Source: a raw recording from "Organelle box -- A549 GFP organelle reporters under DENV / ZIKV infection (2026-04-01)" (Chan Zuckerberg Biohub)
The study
Live human A549 lung adenocarcinoma cells, each well carrying one GFP-tagged organelle marker (SEC61B, TOMM20, EEA1 or CLTA), are filmed in 3D every 6 h on a spinning-disk confocal, either uninfected or infected with Dengue or Zika virus, in two replicate wells per condition.

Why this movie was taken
It is one of 17 uninfected control fields (wells D1, D2) for the CLTA marker, for comparison with 18 Dengue and 17 Zika fields shown with the same layout, scale and fixed contrast. Left: GFP-tagged CLTA, a marker for clathrin-coated vesicles, as a maximum projection that may not span the full cell depth (gamma 0.7; the brightest parts can saturate). Right: label-free phase, one plane. 0.352 µm per pixel. Only 4 frames, at 0, 6, 12 and 18 h after the first frame; cells can move, divide or detach unseen between them. Filming began a few hours after virus was added to the infected wells; this well is uninfected. Bleaching, drift and focus are not corrected. Fields of one well may overlap. The field was not chosen for its content and may be uneventful.

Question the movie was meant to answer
Without virus, do the CLTA signal, its distribution in the cells, and the cells' number and shape change over 18 h, and if so how?

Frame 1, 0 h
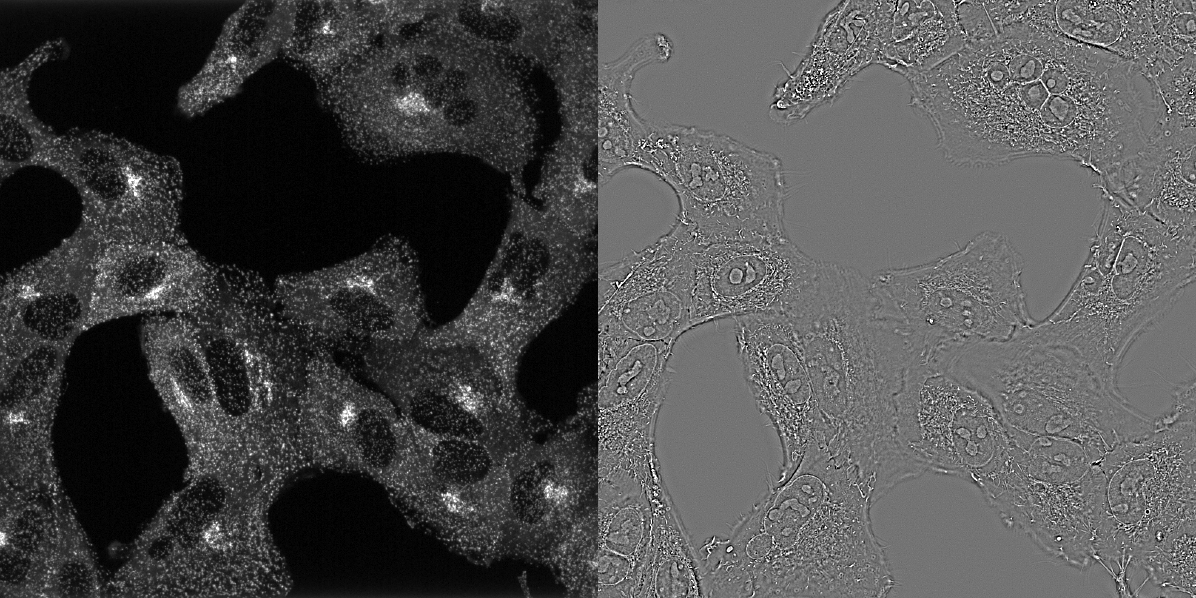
These A549 lung epithelial cells carry GFP on clathrin light chain A, a subunit of the three-legged triskelia that assemble into cages on membranes. In cells generally, clathrin coats bud vesicles inward from the plasma membrane, carrying receptors and nutrients, and also form on the trans-Golgi network and endosomes, where they sort cargo such as lysosomal enzymes. Coats last only seconds to minutes, so images 6 h apart can show the steady-state balance between these pools, not individual vesicles. Dengue and Zika viruses commonly enter by clathrin-mediated endocytosis, and this uninfected well shows how the system drifts without them.

At the start both pools are present: CLTA puncta are scattered across each cell to its spread margins, probably mostly coated pits and vesicles, and a dense cluster sits beside many nuclei, probably trans-Golgi and nearby endosomes. In one elongated cell that pool stretches along the nucleus. Nuclei exclude the diffuse CLTA; puncta over them likely lie above or below in the projection. The cells are flat and attached, with clear nucleoli, and form a connected but open sheet with free space to spread into. None is obviously rounded for mitosis. One very large cell holds several tightly packed nuclei around a single main CLTA cluster, suggesting earlier failed cytokinesis or fusion.

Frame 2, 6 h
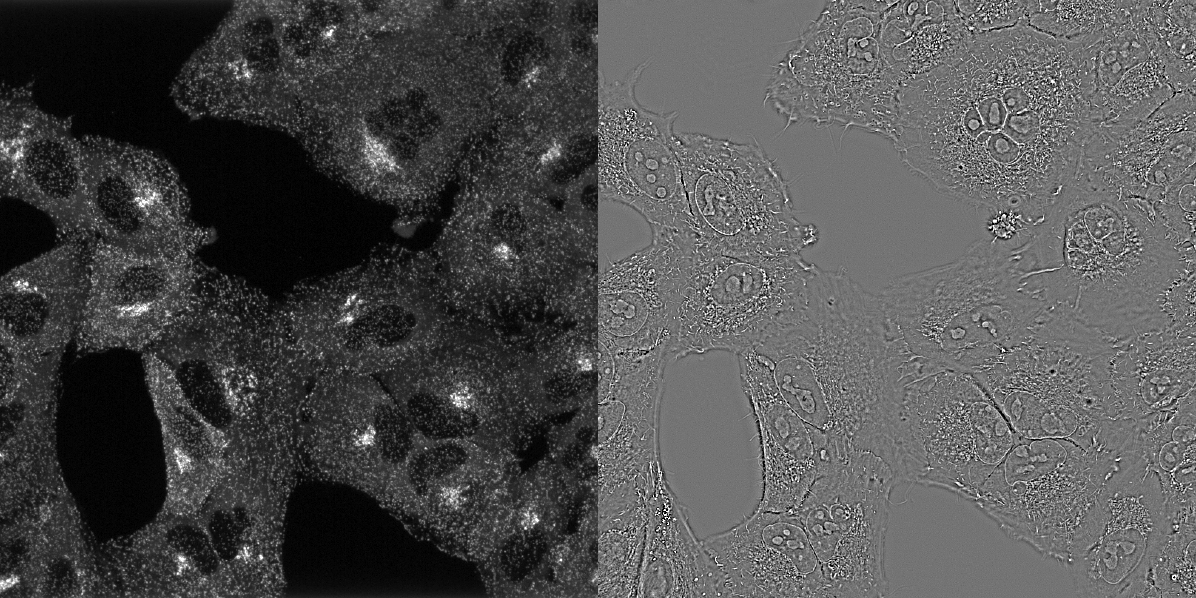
The sheet is closing its gaps by spreading and crawling, while clathrin keeps the same two-pool organization; cells now cover about 75% of the field, up from 63%. The cell that formed a narrow bridge beside the large gap has broadened, the opening on its far side has filled, and the multinucleated cell now nearly meets its neighbours. Rac- and Arp2/3-driven actin protrusion probably powers this in cells with free edges. CLTA puncta reach the newly occupied margins, so coats probably form there too.

The perinuclear pools persist but are remodelled: one has shifted around its nucleus, and the formerly elongated one is more compact, as expected if the Golgi follows a reorienting centrosome. The multinucleated cell keeps its nuclei together, with one main pool now stretched alongside them.

Near the lower edge, one large nucleus with a small companion and a single CLTA cluster has given way to two abutting nuclei of roughly half its size, each with its own cluster and one again with a small companion. An unseen division is the likeliest reading, and a micronucleus may have passed through it, though migration is not excluded. Two small granular bodies with diffuse CLTA, on opposite sides of the gap, are probably cell fragments or blebs; there is no widespread rounding or loss.

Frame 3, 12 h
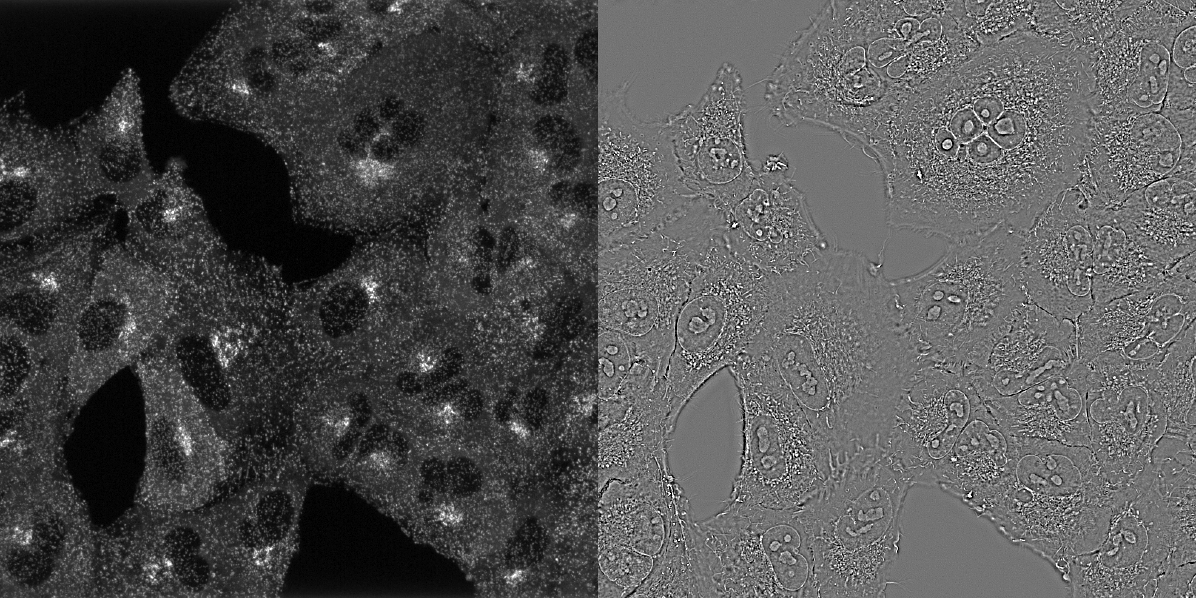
The sheet keeps closing, now probably helped by several divisions as well as by spreading. Where one broad cell bordered the large gap, two smaller cells sit next to each other, each with its own CLTA cluster. Similar pairs now lie at the former bridge cell and at two positions in the crowded part of the sheet, in place of single nuclei: closely set, mostly smaller nuclei, each with a CLTA pool of its own and in most pairs on the side away from its partner. This fits unseen mitoses, after which, in other cells, the Golgi dispersed at division reassembles in each daughter; rearrangement could explain some pairs. Cells cover about 83% of the field, but visible nuclei have risen about in step, so the sheet is gaining cells rather than only stretching them.

The multinucleated cell has advanced into the gap and met the neighbours on one side; the granular body that lay there is gone, its fate unseen, while another remains beside the paired cells. Its nuclei stay clustered around one pool, now more compact. The elongated gap has narrowed too, while a small cleft has opened behind the paired cells.

One bar-like pool has shrunk to a patch, while the elongated cell's compact pool is drawn out along its nucleus again. The ring-like pool has tightened and sits nearer the gap. Peripheral puncta persist. The brightest pools are dimmer, but typical CLTA signal across the cells is not, so this need not mean clathrin loss.

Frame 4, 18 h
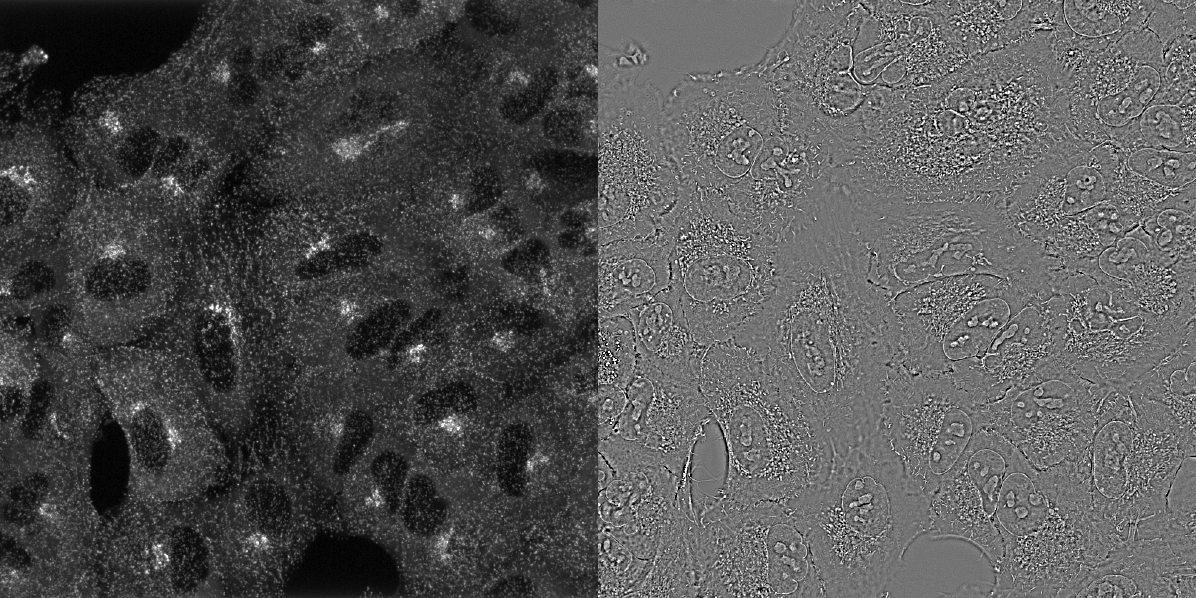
The sheet has nearly closed, with cells covering about 93% of the field. Cells from both sides now cover the large central gap, so the multinucleated cell touches neighbours where it had a free edge, and the paired cells still sit side by side at its border, each with its own CLTA pool. One opening at the field's edge remains, the elongated one has shrunk to a slit, and the lower one to a smooth arc, which might reflect a contractile actin cable, though crawling could also produce it.

In the cell below the closed gap, the CLTA pool, already on the gap side of the flank at 12 h, now caps the gap-facing end of the nucleus and trails down one side. CLTA puncta ahead of it lie in rows across a thin, granule-poor lamella, with similar rows in the thin band behind this cell, where short streaks were present at 12 h. Stress fibres or adhesions probably constrain where coats form or persist. The multinucleated cell's pool has drawn out a streak, while granules now obscure its nuclei, perhaps partly through focus.

Over 18 h these uninfected cells closed most gaps by adding cells as well as spreading, remodelling their perinuclear pools while keeping both CLTA populations. The brightest pools are dimmer than at the start, but typical CLTA signal is little changed; other uninfected fields dim in the same way, so bleaching or another shared cause is likelier than a change particular to these cells.

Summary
Clathrin in these A549 cells keeps two steady-state pools: scattered puncta, probably mostly plasma-membrane coats and vesicles, and a dense cluster beside the nucleus, probably trans-Golgi and endosomes. Because coats turn over in seconds to minutes, the 6 h frames show only how this balance is maintained while the cells rearrange.

At 0 h the cells form an open network around large gaps, covering about 63% of the field. By 6 h they have broadened into free space, probably by actin-driven protrusion, puncta occupy the new margins, and one large nucleus near the lower edge has probably become two. By 12 h about four pairs of closely set, mostly smaller nuclei, each nucleus with a CLTA pool, lie where single nuclei had been, which suggests several unseen divisions. By 18 h cells cover about 93%, including the central gap, leaving a slit, a lower arc and open space at the upper edge. Perinuclear pools shift and change shape throughout, probably with Golgi and centrosome position. A multinucleated cell spreads and keeps its nuclei grouped beside one main pool.

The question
This movie answers the question partly. CLTA distribution is stable in kind: puncta and perinuclear clusters persist in all four frames, although individual clusters move, compact or stretch. Typical CLTA signal across the cells barely changes, but the brightest structures dim: the level exceeded by the top 1% of cell area falls by about a fifth. Three other uninfected fields, from both wells, show the same stepwise fall, and bright pools also dim in one Dengue and one Zika field, so it is not specific to this field or to infection. Bleaching, focus, cell thickness or a culture-wide change cannot be separated. Nuclei in view rise from about 22 to about 37 (a hand count, the multinucleated cell taken once), probably through division plus migration into the field; no mitosis is caught. Covered area per nucleus falls only slightly, about 10%, within counting error, so the gaps are filled largely by added cells rather than by each cell spreading further. Cells change from elongated shapes with free edges to a nearly continuous sheet. Widespread rounding or loss is absent. This is one field, without automated cell tracking.

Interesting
1. The multinucleated cell retains its grouped nuclei, five of them distinct through 12 h, with one main CLTA pool that becomes a streak at 18 h. Its centrosomes and Golgi may be clustered into a shared centre. The persistence is clear; the mechanism is a guess. Label centrosomes, microtubules and Golgi, and film frequently to see whether it attempts division.

2. At 18 h, CLTA puncta line up in rows across the lamella covering the former gap and in a thin band behind the same cell, where short streaks already lay at 12 h. Stress fibres or adhesions may position coats, perhaps including long-lived plaques. The alignment is moderate and local, the cause uncertain. Image actin, paxillin and AP-2 by TIRF, then inhibit contractility.

3. In the cell below the closing gap, the CLTA pool moves from the flank of the nucleus at 0 and 6 h toward the gap at 12 h and caps the gap-facing end by 18 h. This could reflect centrosome and Golgi polarization during migration, but one cell cannot exclude chance. Measure pool angles relative to free edges in many tracked cells, with Golgi and centrosome markers and Cdc42 inhibition.

